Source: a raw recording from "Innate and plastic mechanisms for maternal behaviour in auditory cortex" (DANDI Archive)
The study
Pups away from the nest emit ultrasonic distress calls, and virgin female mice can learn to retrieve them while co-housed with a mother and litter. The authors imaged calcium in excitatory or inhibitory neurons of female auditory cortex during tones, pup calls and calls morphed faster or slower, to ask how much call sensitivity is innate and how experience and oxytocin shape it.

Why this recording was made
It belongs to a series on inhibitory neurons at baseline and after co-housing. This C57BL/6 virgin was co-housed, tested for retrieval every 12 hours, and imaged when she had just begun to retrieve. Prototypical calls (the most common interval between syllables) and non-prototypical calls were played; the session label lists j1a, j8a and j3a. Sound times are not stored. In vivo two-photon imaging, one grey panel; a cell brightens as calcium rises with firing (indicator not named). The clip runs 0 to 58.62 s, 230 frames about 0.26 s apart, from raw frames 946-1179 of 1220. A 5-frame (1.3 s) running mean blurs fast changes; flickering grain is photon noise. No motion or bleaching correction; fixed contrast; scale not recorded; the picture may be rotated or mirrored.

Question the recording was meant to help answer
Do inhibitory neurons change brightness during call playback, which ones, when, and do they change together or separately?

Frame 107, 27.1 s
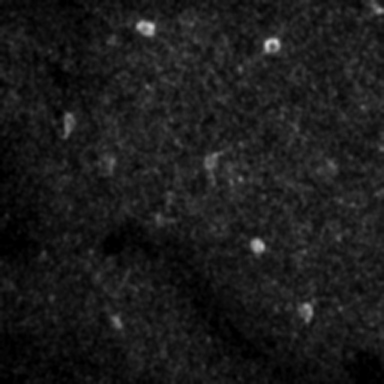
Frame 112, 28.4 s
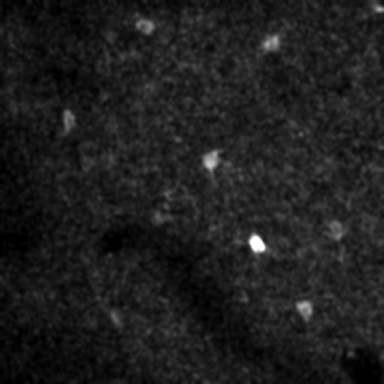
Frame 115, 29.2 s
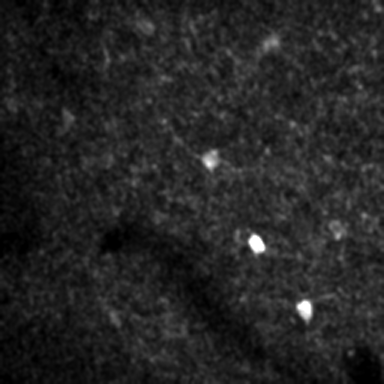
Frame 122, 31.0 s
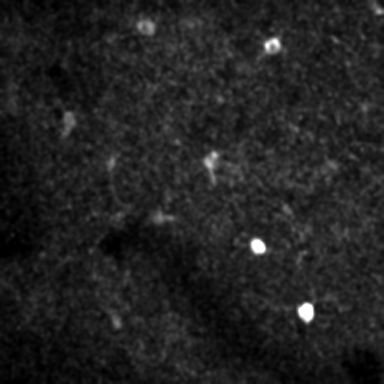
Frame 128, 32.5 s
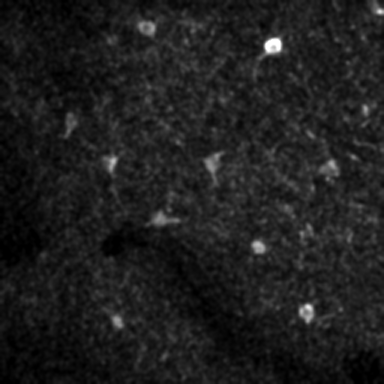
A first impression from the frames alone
Staggered recruitment but nearly shared end of a strong two-cell bout during tissue movement. Seen: the round soma is near-white at 28.4 s while the lower-right soma is still dim. The lower-right soma is near-white by 29.2 s, both are near-white at 31.0 s as other cells regain earlier outlines, and both fall to about half near 32.1 s. Known: brief spiking gives a fast calcium rise and slower clearance. Inference: both cells probably fired, recruited about a second apart and released together, possibly by a movement or arousal signal with different thresholds. The bout begins midway through the inferred sound cycle, so a direct call response is less likely. Saturation hides the true peaks and the start of each decay, and focus could add to the rise.

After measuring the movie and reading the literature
Two inhibitory neurons share bouts during tissue shifts
In one mouse's hearing cortex, two inhibitory nerve cells brightened together in four large episodes, all of them while the tissue shifted, with one cell more than a second ahead in two of the four and the two fading together in three.

Two inhibitory neurons in one mouse's auditory cortex seemed to fire in a staggered bout during tissue movement. What drives such bouts cannot be tested here: there is no behaviour trace, z-stack, unclipped raw signal or sound timing.

The sequence itself is there. The round cell leaves baseline at 27.1 s, and the lower-right cell about a second later. With registration blind to both cells, the lag is 1.3-1.4 s at small rises. A rim measure free of clipping but mixed with neuropil gives only 0.36 s. Both fall through half-height near 32.0 s. It is not strictly a two-cell event: a third soma doubles too.

Focus is the main worry, because the tissue shifts by 3.5 px and some somata blur while another appears. Frames matched on background texture help. The lower-right cell is brighter leaving than entering in 7 of 7 matches in this bout and 9 of 9 in a bout of the sister movie. The round cell gives no such difference here, but in the sister movie it doubles twice with 1 px shift or less against well-matched quiet frames. Calcium rises are thus well supported, although the peak frames have no good quiet match and their amplitude may be inflated.

The sister movie, same mouse and field, repeats the partnership. Over both movies there are four joint bouts, all with shifts of at least 1.9 px. The stagger appears in two of four and the shared end in three of four. The round cell also fires in two further bouts almost without shift, and three small shift episodes left the lower-right cell quiet. The pair has the highest of 45 correlations in both movies, but this drops to 0.53 when the two main bouts are removed. So a tendency to be co-active with movement is seen; a rule of recruitment order is not.

A movement or arousal signal is the simplest common driver, but that is inference. Unequal thresholds are untested. The common ending may simply follow the end of movement, about a second earlier in three bouts. The flagged bout is off the inferred 10.24 s call cycle, though two of the four joint bouts fall within its response window.

Interneurons co-recruited with arousal, including VIP cells in auditory cortex, are already described. The source paper could not be opened, and its record mentions no such bouts. What remains is a modest new example in one mouse.

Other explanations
(a) Focus change alone, about 7% as full account: for, two somata blur, a new one appears, R in the main bout has almost the same brightness on entry and exit at matched plane (ratio 0.81-1.39), and peak frames lack a good quiet match; against, LR entry/exit difference and R bouts without shift. Focus contributing to amplitude or to the shared end: about 50%. (b) Shared end is passive: both cells clear calcium, or the plane returns, after the shift stops; shift >1 px ends 16.1, 30.7 and 12.0 s and cells fall about 1 s later in those 3 bouts. As likely as an active common release, untested. (c) Call response, about 10% for the flagged bout: onset phases of R bouts are 7, 15, 32, 20, 2, 15 of 40. Against the off-cycle reading: sister 41 s (phase 2-3) and main 15 s (6-7) do fall in the sound-response window. (d) Sound-triggered movement or startle: cannot be excluded. (e) Different thresholds, or direct coupling: untested.

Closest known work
Nearest opened: PMC9683790 (passages): VIP interneurons, including auditory cortex, recruited together by reinforcers (49-60% simultaneously active), with activity related to pupil and running. Same: co-recruited interneuron subset linked to state. Differs: known cell type, measured behaviour, reinforcer-driven. Left as new: a particular pair with variable 0-2 s stagger and mostly shared end, in one mouse. PMC8153252 (opened): cerebellar Golgi cells with a common movement-related mode and early or late/sustained classes; differs in region and in onset spread (about 0.1 s). PMC5030095 (opened, passages; abstract): VIP, SST and PV cells raise activity with locomotion in V1, SST mixed. PMC6751373 (opened): reviews raised narrow-spiking firing during movement in auditory cortex, with inconsistencies. PMC13326863 (opened): whisking and twitches modulate auditory cortex, excitatory cells imaged. PMC8058405, PMC7318612: abstracts only, not opened.

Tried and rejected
Focus alone: rejected for LR in two bouts and for R in two no-shift bouts, not excluded for peak amplitude. Registration driven by the bright cells: rejected, blind and full displacement agree at r 0.99 and 1.00. Fixed lag: rejected (about 1.4, 0.8-2.3, 0-0.4 and 0.2-0.3 s). Averaging, clipping, projection or excerpting: no projection was used in these movies; the symmetric 5-frame mean blurs but cannot order two cells, and clipping distorts peaks, half-levels and ends; each clip is about 230 of 1220 frames, so bout counts may not represent the sessions. Cycle: the period search favoured 40 frames in rec_15980896 (0.47) but 59 and 58 in the main movie. TR opposing R: correlations -0.35/-0.47 vanish in still frames (0.03/-0.07), so focus loss fits better. Other animals: rec_15981003 alone had shifts >2 px, cells of uncertain identity.

